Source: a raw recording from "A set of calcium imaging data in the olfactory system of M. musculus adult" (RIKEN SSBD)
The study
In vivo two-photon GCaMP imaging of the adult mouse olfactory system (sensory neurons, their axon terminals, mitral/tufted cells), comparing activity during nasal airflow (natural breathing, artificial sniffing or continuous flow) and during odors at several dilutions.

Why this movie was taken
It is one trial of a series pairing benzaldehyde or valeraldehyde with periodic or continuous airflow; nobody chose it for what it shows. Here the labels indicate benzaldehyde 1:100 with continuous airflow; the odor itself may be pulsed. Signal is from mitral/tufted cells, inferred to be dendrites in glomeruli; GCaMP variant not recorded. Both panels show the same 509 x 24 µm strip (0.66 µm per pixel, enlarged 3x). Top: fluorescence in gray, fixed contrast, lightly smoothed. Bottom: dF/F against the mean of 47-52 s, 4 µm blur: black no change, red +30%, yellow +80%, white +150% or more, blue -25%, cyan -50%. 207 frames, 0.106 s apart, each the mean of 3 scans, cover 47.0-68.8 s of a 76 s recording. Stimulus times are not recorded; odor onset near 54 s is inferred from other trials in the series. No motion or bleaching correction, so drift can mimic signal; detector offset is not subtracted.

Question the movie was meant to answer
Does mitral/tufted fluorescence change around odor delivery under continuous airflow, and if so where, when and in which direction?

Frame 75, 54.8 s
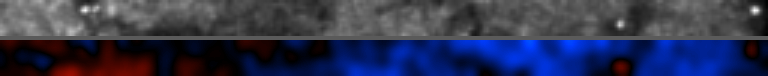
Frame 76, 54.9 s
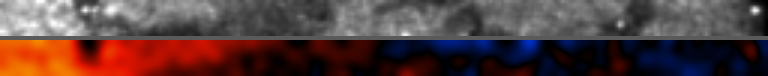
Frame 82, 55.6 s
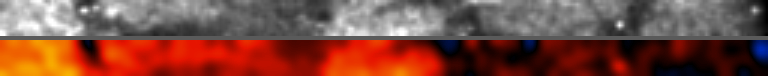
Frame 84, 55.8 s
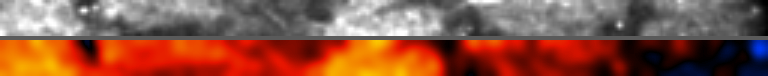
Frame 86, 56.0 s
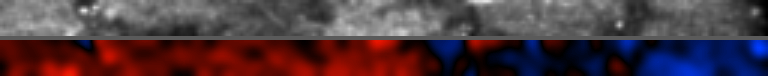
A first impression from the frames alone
A brief shared loss of tuft calcium precedes the first excitation. Seen: the patch beyond and the neighbour are already below average at 54.4 s. The far end and central patch dip at 54.5-54.8 s (about 12-17%), and the strip returns to baseline as the far end jumps at 54.9 s. The notes report the same dip in a repeat trial. Even tufts that are strongly excited 0.1-0.2 s later take part, so this is not odor-specific suppression. Inference: resting, flow-driven firing may be removed, either by fast wide-field inhibition from glomeruli outside the strip that respond earlier, or by a short airflow interruption as the odor line switches in. Puncta change brightness and the kymograph edge starts to darken in the same interval, so depth motion may add to it.

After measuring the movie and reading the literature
Brief shared calcium dip before odor excitation
In four of four odor trials with a steady stream of air, calcium in some neighboring output-cell dendrites of a mouse olfactory bulb fell for about a third of a second just before the odor excited them, and in the two benzaldehyde trials the whole imaged strip took part; whether inhibition or a disturbed airflow causes it is untested.

The deciding tests could not be run: there is no clean-air valve trial, airflow record, sensory-terminal movie or periodic benzaldehyde movie among those opened. The dip is seen; its cause is inferred.

Under continuous airflow the tufts in this strip rest at a steady calcium level. Just before odor excites them, that level falls. The neighbor and the patch beyond dip in four of four continuous-flow trials, the central patch in three of four, and the whole strip in two of four, both with benzaldehyde. In movie 137 the minima range from -11% to -31%, deeper than first reported, although the unknown display black level makes percentages approximate. The three right-hand patches together fall 13-28% over three frames; the worst pre-odor excursion is 6.8%. With benzaldehyde, all patches reach half-dip within 0.12 s of one another (137) or 0.03 s (136), about 0.3 s before the first excitation.

The dip survives subpixel registration in all four trials. It is in the gray fluorescence itself, so dF/F scaling did not create it; averaging three scans blurs timing to about 0.1 s but cannot produce a fall over three or four frames. Focus change is not fully excluded: structure begins to change within the dip, and in each valeraldehyde trial one of two dark gaps dims nearly as much as the neighbor.

Either the circuit inhibits flow-driven activity or the flow falters. Continuous mitral firing in continuous airflow is reported (PMC3027679). In the two periodic-flow valeraldehyde trials, as the left patches rise, the central patch misses its usual sniff response by about 45% of rest fluorescence in both and the beyond patch by 19-26%. The neighbor is suppressed in only one of two, although it follows clean air as strongly. So an early, odor-linked, patch-selective suppression exists here with valeraldehyde, which simple airflow loss does not explain unless early excitation masks it. But these trials show no shared drop before excitation beyond noise, and a sniff trough could hide one. That the same suppression causes the benzaldehyde dip is therefore inference. The synchrony of that dip fits a flow transient equally well, as does published work linking suppressed calcium to reduced glutamate input (PMC8059884). I put inhibition at about 48% and flow disturbance at about 43%.

The nearest result I opened, PMC12236928, shows early glomeruli suppressing later ones within tens of milliseconds. What remains is a shared loss of resting tuft calcium before excitation under continuous flow, in one strip. I found no report of it, but the source paper could not be reached and may plot these trials.

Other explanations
1. Short airflow disturbance at valve switching (about 43%). For: the benzaldehyde dip is shared, synchronous, precedes excitation, is close in depth to the ordinary sniff trough (about -25 to -30%), and no shared pre-excitation drop was detected with periodic flow. Against: it does not explain the patch-selective suppression in periodic trials. In valeraldehyde continuous trials the 0.6 s rhythm during odor is small in neighbor and beyond (0.04-0.06, against 0.11-0.19 with periodic flow), so flow probably does not stop each cycle. But in benzaldehyde continuous trials the neighbor rhythm is 0.18-0.19, so pulsed flow is not excluded there. A single onset transient remains possible in all.
2. Motion or focus change (about 6%). For: a shift follows closely, structure changes during the dip, and some gaps dim as much as patches in valeraldehyde trials. Against: the dip survives registration in four of four and starts before the later image plane contributes in 137.
3. Laser or detector change (about 1%). Against: left patches do not fall in valeraldehyde trials, and in 141 rise as the right ones fall.
4. Chance resting fluctuation (under 1%).
5. Temperature or humidity of the odor line altering sensory input (about 2%): untestable here.

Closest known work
Nearest: PMC12236928 (opened in passages). Early-activated glomeruli suppress mitral/tufted cells of later ones by lateral inhibition that begins about 30 ms into the response and lasts more than 180 ms. Same: fast odor-evoked interglomerular suppression. Differs: it describes brief excitation, then suppression of later input. What is left as new is a shared loss of resting tuft calcium before excitation under continuous flow, whole-strip in two trials with one odor.
PMC6597857 (opened in passages): inhalation-linked suppression in mitral/tufted GCaMP6f signals, rare at slow artificial inhalation, sometimes with clean air; interneurons respond earlier than most mitral cells. The passages read describe no shared dip before excitation.
PMC8578712 (opened in passages): suppressive tuft calcium responses survive GABA-B block and disappear with APV+NBQX. Differs: suppression during odor.
PMC8059884 (opened in passages): suppressed mitral/tufted calcium nearly always accompanied by suppressed glutamate input. Favors an input-loss reading, so against mine.
PMC4919110 (opened in passages): feedforward inhibition, slow and prolonged, in monoclonal-nose mice.
PMC3027679 (opened in passages): odorless airflow drives bulb rhythm; cites continuous mitral firing in continuous airflow. Supports flow-driven rest activity.
PMC6397952 (opened in passages): equalizes flows to minimize valve pressure transients, so the flow rival is a recognized hazard.
PMC8813909 (opened in passages): voltage imaging; nothing relevant in the passages.

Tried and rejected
- Phase test: the odor-period rhythm is 1.67 Hz and its back-extrapolated trough lies 0.02-0.16 s from the dip in all four continuous trials. Rejected as evidence, since any event just before the first periodic excitation would fall there.
- Spatial matching of dip to sniff-trough profile: right-half correlations from -0.04 to 0.56, undecided; it does not support a common cause.
- Absolute level at the dip against the sniff trough: not used, because baselines and image planes differ between movies.
- First trace measurement used region coordinates beyond the strip width; its labels are wrong and it was redone in a check.
- Brightest-pixel control: dominated by bright neuropil, so not a gain test.
- Relative sharpness: unchanged in 137 until frame 75, but falls at 141 frame 75; not decisive for axial motion.

